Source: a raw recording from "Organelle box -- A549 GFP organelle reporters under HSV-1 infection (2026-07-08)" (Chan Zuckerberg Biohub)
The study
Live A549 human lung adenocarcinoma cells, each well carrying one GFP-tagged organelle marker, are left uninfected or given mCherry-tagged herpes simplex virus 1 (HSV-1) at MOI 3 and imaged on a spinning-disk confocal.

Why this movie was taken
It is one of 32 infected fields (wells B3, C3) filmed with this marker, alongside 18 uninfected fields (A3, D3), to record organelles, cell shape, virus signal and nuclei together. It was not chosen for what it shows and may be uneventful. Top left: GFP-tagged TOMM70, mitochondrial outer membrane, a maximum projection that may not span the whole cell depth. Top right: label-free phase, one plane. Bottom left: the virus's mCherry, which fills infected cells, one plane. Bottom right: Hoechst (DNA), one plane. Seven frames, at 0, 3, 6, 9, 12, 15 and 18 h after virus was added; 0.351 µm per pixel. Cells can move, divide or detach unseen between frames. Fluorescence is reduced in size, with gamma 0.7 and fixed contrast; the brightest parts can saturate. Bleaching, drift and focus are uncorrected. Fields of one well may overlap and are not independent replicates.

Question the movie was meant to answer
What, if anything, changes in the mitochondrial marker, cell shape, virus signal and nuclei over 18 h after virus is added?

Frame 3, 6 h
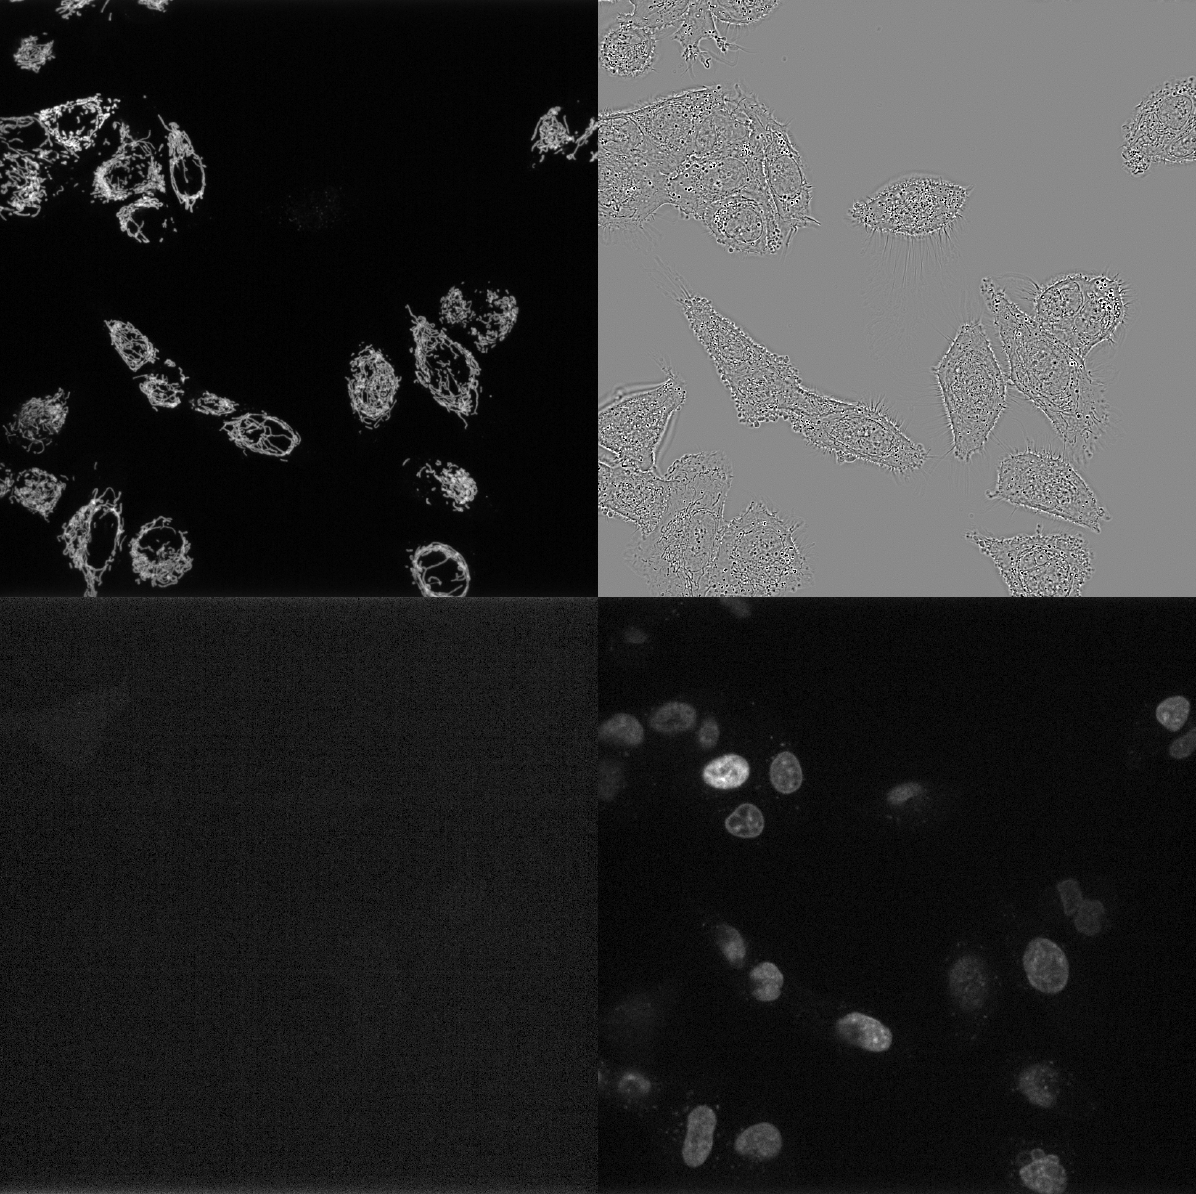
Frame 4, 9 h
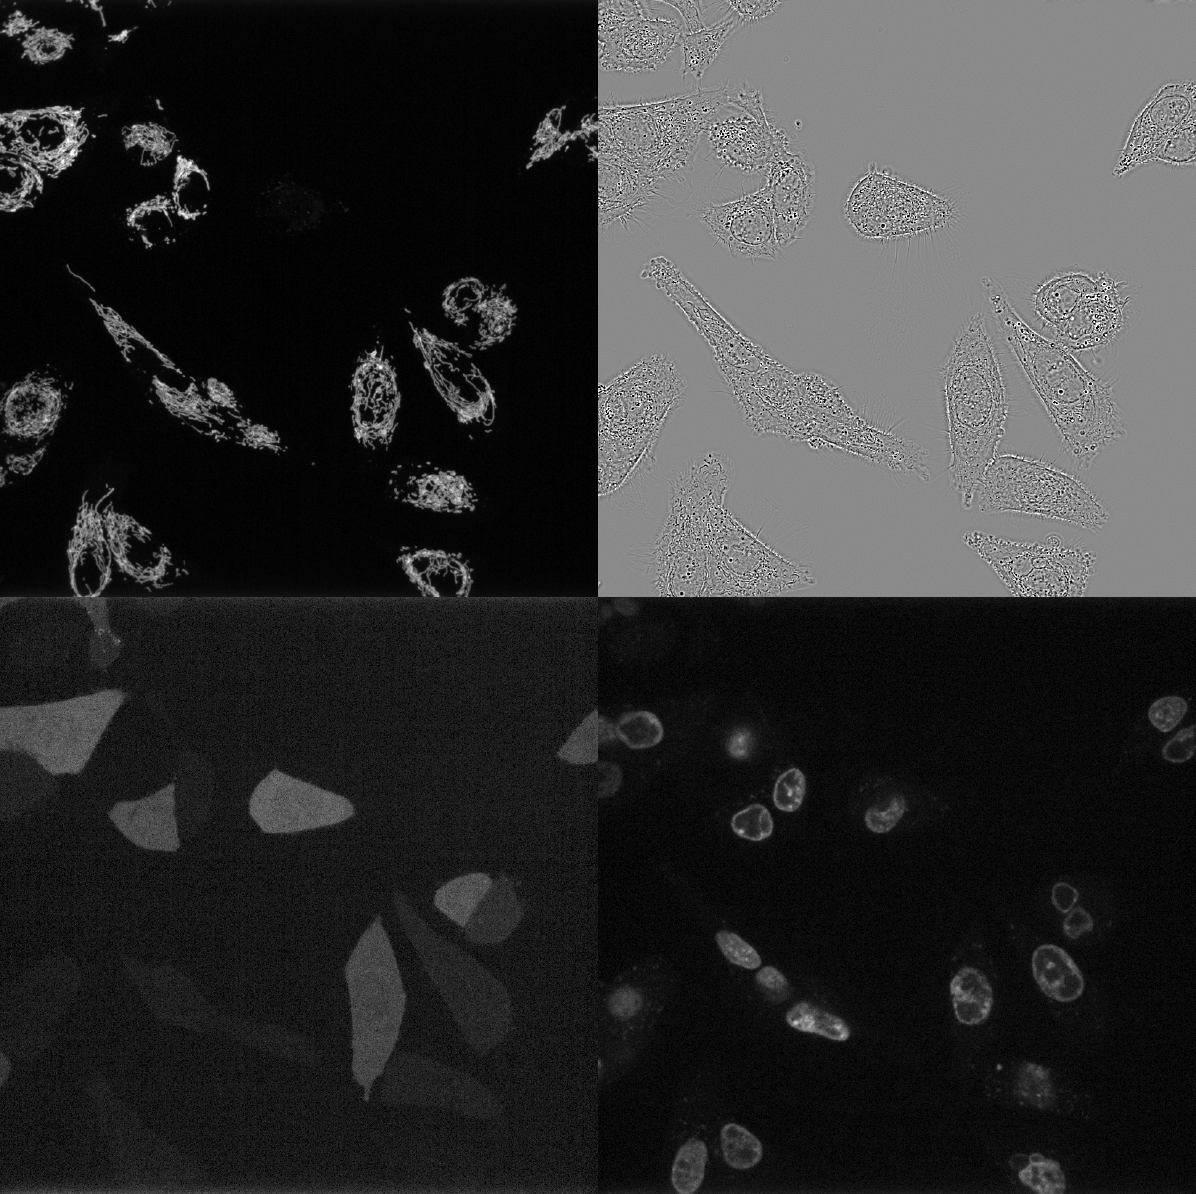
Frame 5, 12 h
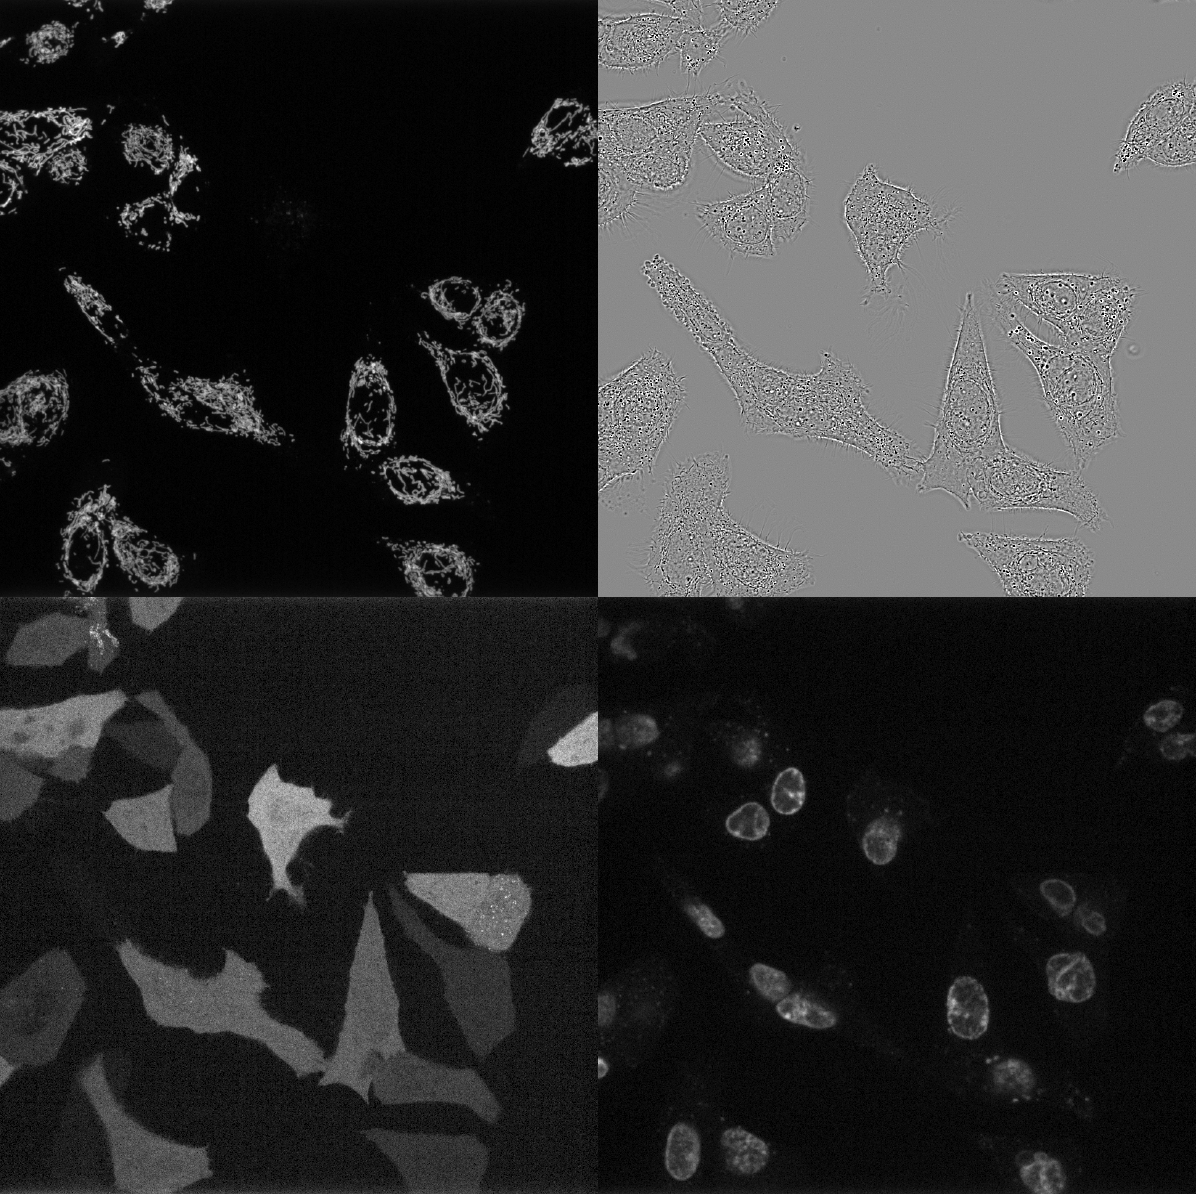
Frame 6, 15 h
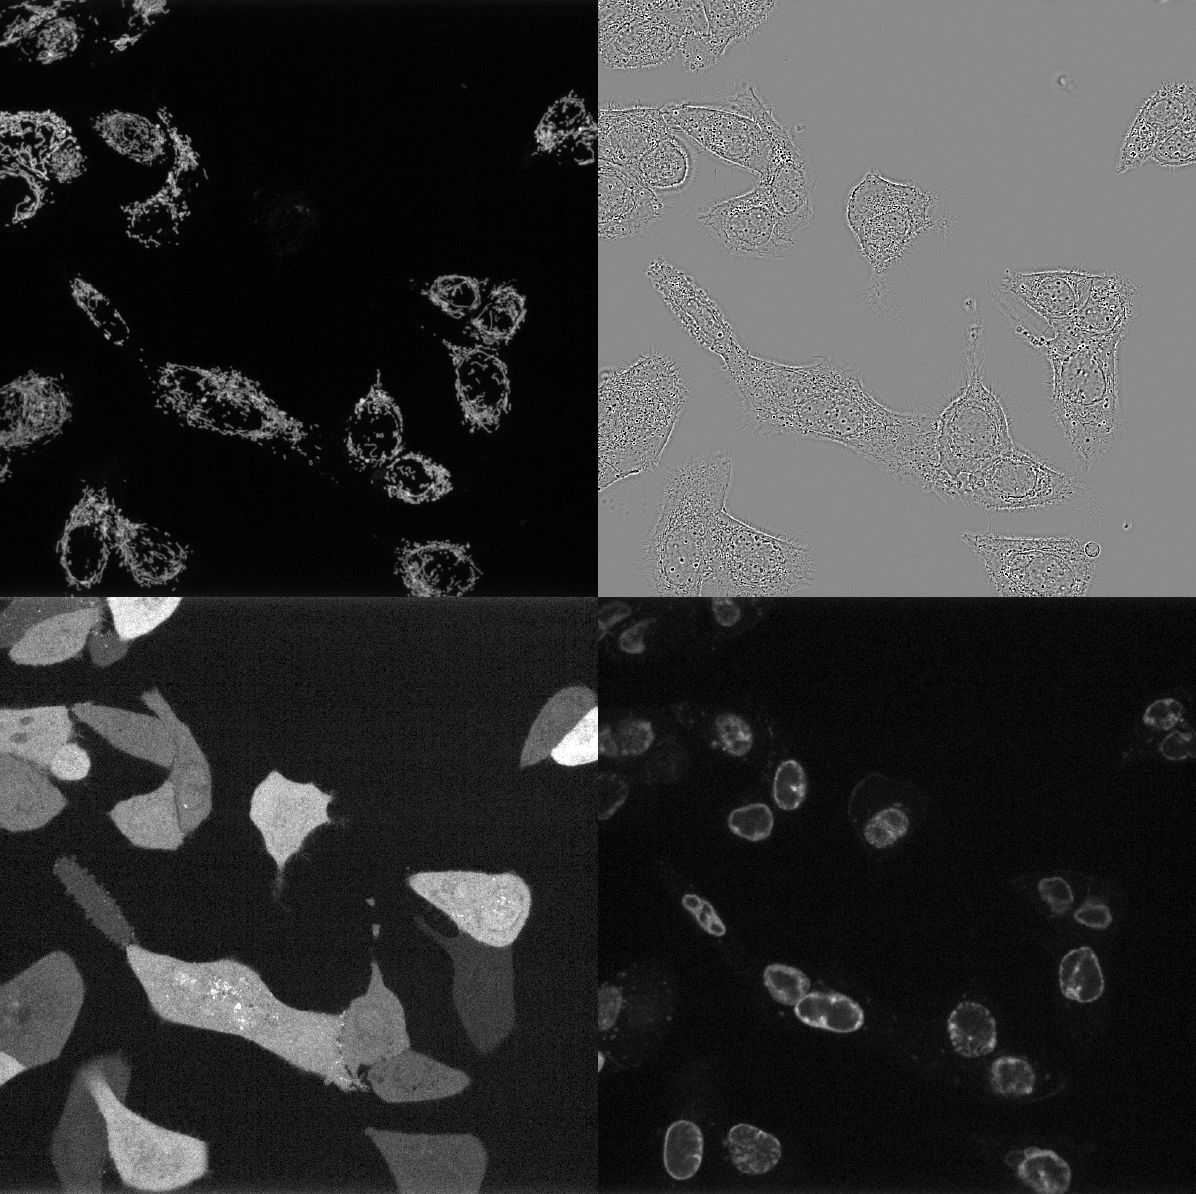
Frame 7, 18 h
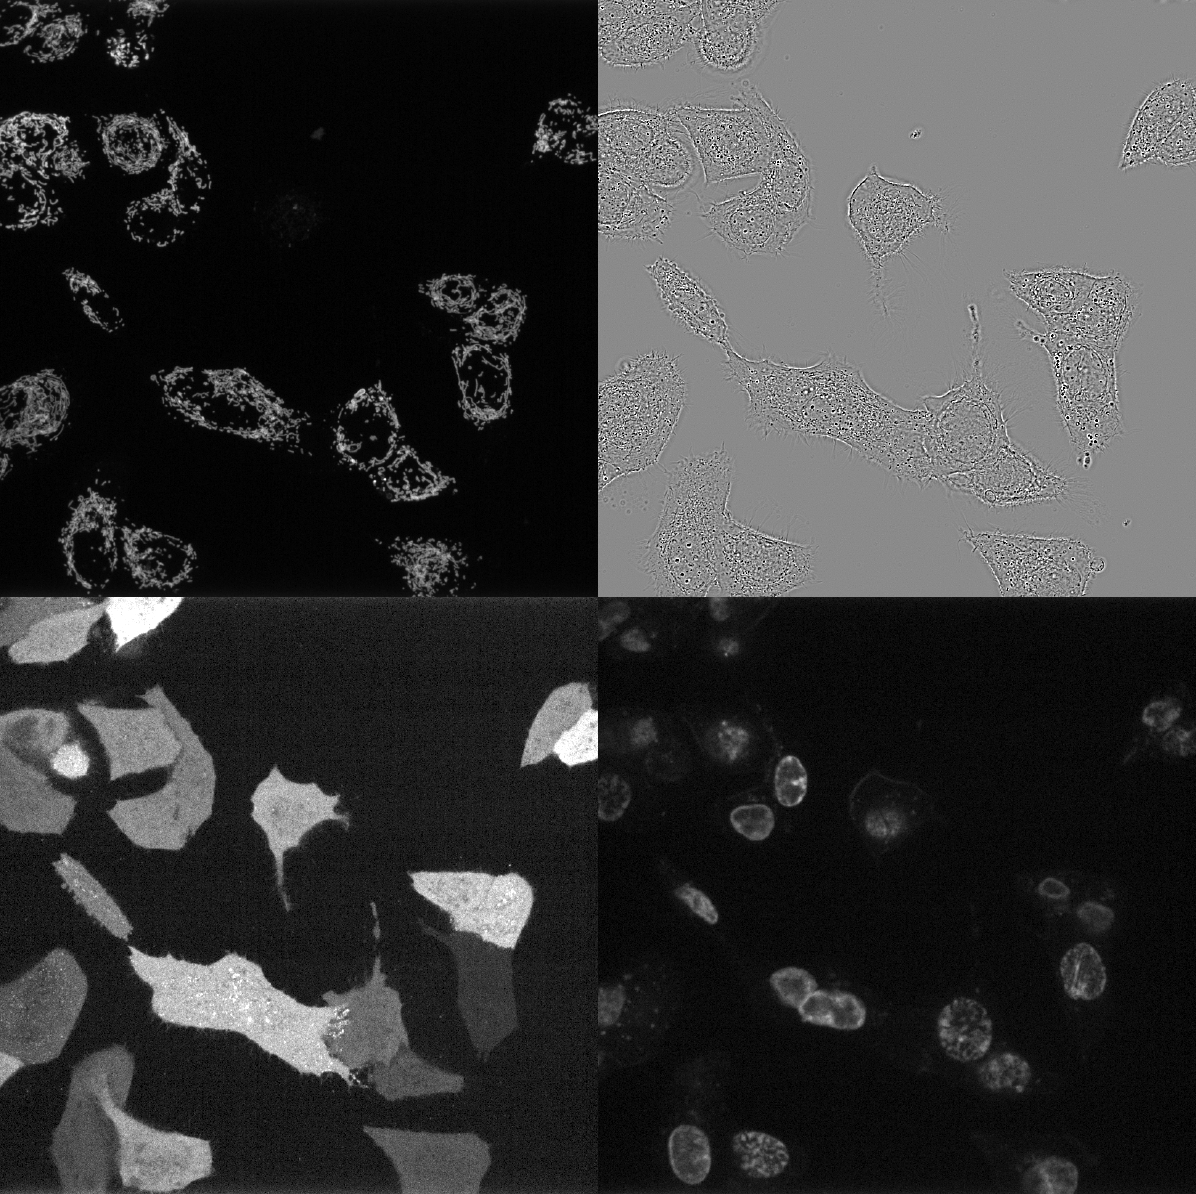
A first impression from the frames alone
Two cells appear to become one two-nucleus body, with an abrupt reporter rise between 9 and 12 h. Frames: the nuclei are in separate cells at 0-6 h, move from about 39 to 21 µm apart by 9 h, and touch inside one evenly mCherry-filled body from 12 to 18 h, with no internal border in phase or reporter. The body is faint at 9 h and strong at 12 h. Inference: virus-induced fusion with nuclear gathering, early in infection. Wild-type HSV-1 strains usually fuse cultured cells little, so fusion of a recently divided daughter with a non-sister would be notable. Sister re-fusion is excluded, because the other daughter stays separate with a sharp reporter step.

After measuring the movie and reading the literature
Herpes-infected lung cells merge into multinucleate bodies
In lung cancer cells given a red-tagged herpes simplex virus, two neighbouring cells lose the border between them, share an even red signal and bring their nuclei together by 12 h, most likely by cell fusion of a kind already known for some herpes strains.

What cannot be tested comes first: there is no membrane dye, z-stack, fusion block or strain name, so fusion is inferred from loss of border and sharing of contents, and its viral cause is untested.

In this field two cells become one two-nucleus body. At 6 h the lower daughter of the division and its lower neighbour show a phase border and separate mitochondria. Their nuclei close from 38.6 µm to 21 µm by 9 h and touch by 12 h. The virus reporter fills one faint outline at 9 h and is even along the body from 12 to 18 h. The sister stays behind a steep step, so this is not failed division. One weakness is that both partners were equally faint at 9 h, so no step was seen to collapse.

A neighbouring pair shows that. A triangular and a crescent cell keep a sharp step to 15 h; by 18 h the border has opened around a small island and the levels nearly match. The bright cell's fall is not proof, since three sampled cells outside the pair also dim then.

A tracking test asked how often nuclei start at least 28 µm apart, come within 21 µm and stay. It found 15 of 364 pairs in four infected movies (2, 5, 3, 5) and 0 of 312 in two controls, and it recovered the pair above. Pairs are not independent and shrinking cells could add some, so these are candidates. In C3_1 several nuclei from separate mitochondrial groups share one evenly filled body by 9 h. A filling patch in B3_9 is weaker, because separate mitochondrial rings persist. Two other scores, nuclear crowding and whole-field mitochondrial unevenness, did not separate infected from control, and many infected neighbours keep sharp steps to 18 h.

The first reader's account needs two corrections. The reporter jump is ordinary late onset, although steepest here among six cells sampled. And merging at 6-12 h is not very early.

The likeliest explanation is fusion of infected neighbours followed by nuclear gathering. The record names no strain. Published work says HSV-1 rarely fuses cells without syncytial changes or a drug and that syncytial variants arise readily in culture, so a syncytial strain or stock variant is the plainest cause. The nearest opened paper, PMC5962101, already describes infected cells fusing by 12 h; only the setting is new. The practical message is that analyses of these wells should not assume one nucleus per cell after about 9 h.

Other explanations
1. Overlap or tight contact of two cells with equal reporter, no fusion: about 14% for this chain. For: both were equally faint at 9 h and no step collapse was seen; single plane. Against: no border in phase or mCherry for three frames, while other contacts in the same field keep lines or steps.
2. Wrong nuclear identity, e.g. a binucleate cell: about 3%. Against: three nuclei in fixed order at every frame.
3. Re-fusion with the sister: about 2%. Against: the sister keeps its step to 18 h.
4. Spontaneous or pre-existing multinucleate A549 cells: about 1-3%. Against: 0 of 312 control pairs converge and stay. Limit: two controls, denser and dividing, no cytoplasmic fill.
5. Convergence of nuclei from infection-related shrinkage, without fusion: may explain some of the 15 pairs; does not explain the lost border in the chain.
6. Reporter jump from joining a bright cell: under 5%; both partners dark at 6 h and faint at 9 h.
7. Projection, averaging, excerpting or display: mCherry, Hoechst and phase are single planes, so projection cannot make the even fill, though one plane can miss a slanted membrane. TOMM70 is a maximum projection, so stacked cells could look pooled. Profile averaging could hide a thin line, but raw crops show none. Three-hour gaps hide the moment of merging. Fixed contrast saturates only the brightest cells; the 12 h chain is well below.

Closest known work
Nearest, PMC5962101 (opened in passages): fusion is rare in HSV-1 infection; wild type fuses with salubrinal by 12-18 h; syn mutants fuse without it; gK syn mutants prefer infected partners, gB syn mutants uninfected ones. Same: infected cells fusing by 12 h, MOI up to 3. Differs: no salubrinal mentioned in this record, A549, live. 
PMC12499918 (opened in passages): HSV-1 rapidly evolves syncytial variants in Vero cells; gK mutants form syncytia on entry even with viral DNA replication blocked. Differs: Vero, counts of nuclei, known mutants. 
PMC10892784 (opened in passages): strain ANG forms syncytia through gB A855V and can fuse cells from without. Differs: strain, cells. 
PMC13556964 (opened in passages): review of syncytium-forming HSV-1; 'A549' returned no passage. 
PMC3131258 (abstract only): HF, a spontaneously occurring fusogenic HSV-1 strain. 
PMC6249643 (opened in passages): label-free HSV-1 time course in HeLa; no HSV-1 fusion in passages read. 
PMC11166935 (abstract only): label-free organelle dynamics to syncytium formation, in SARS-CoV-2. 
Left as new: only the setting (A549, mitochondrial marker, lineage of one daughter).

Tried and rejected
Nuclear crowding (fraction with a neighbour under 17 µm) overlaps between infected and control. Whole-field TOMM70 unevenness falls in C3_1 (0.22 to 0.15) and C3_10 (0.18 to 0.14), little in B3, flat in A3_4, wavering in D3_5. First 9 h axis profile missed the narrow waist and gave a false dip; redone inside a mask. A fall in the bright triangle cell was considered as proof of mixing and rejected, because three sampled cells outside that pair fall too. Upper right pair and B3_9 patch kept as weak. Converging pairs were not scored blind or individually confirmed; one C3_1 track (12, 18, 30, 17 µm) may be a linking error or a return, and a second pair in the main movie was not examined. Only 2 of 6 listed controls opened.

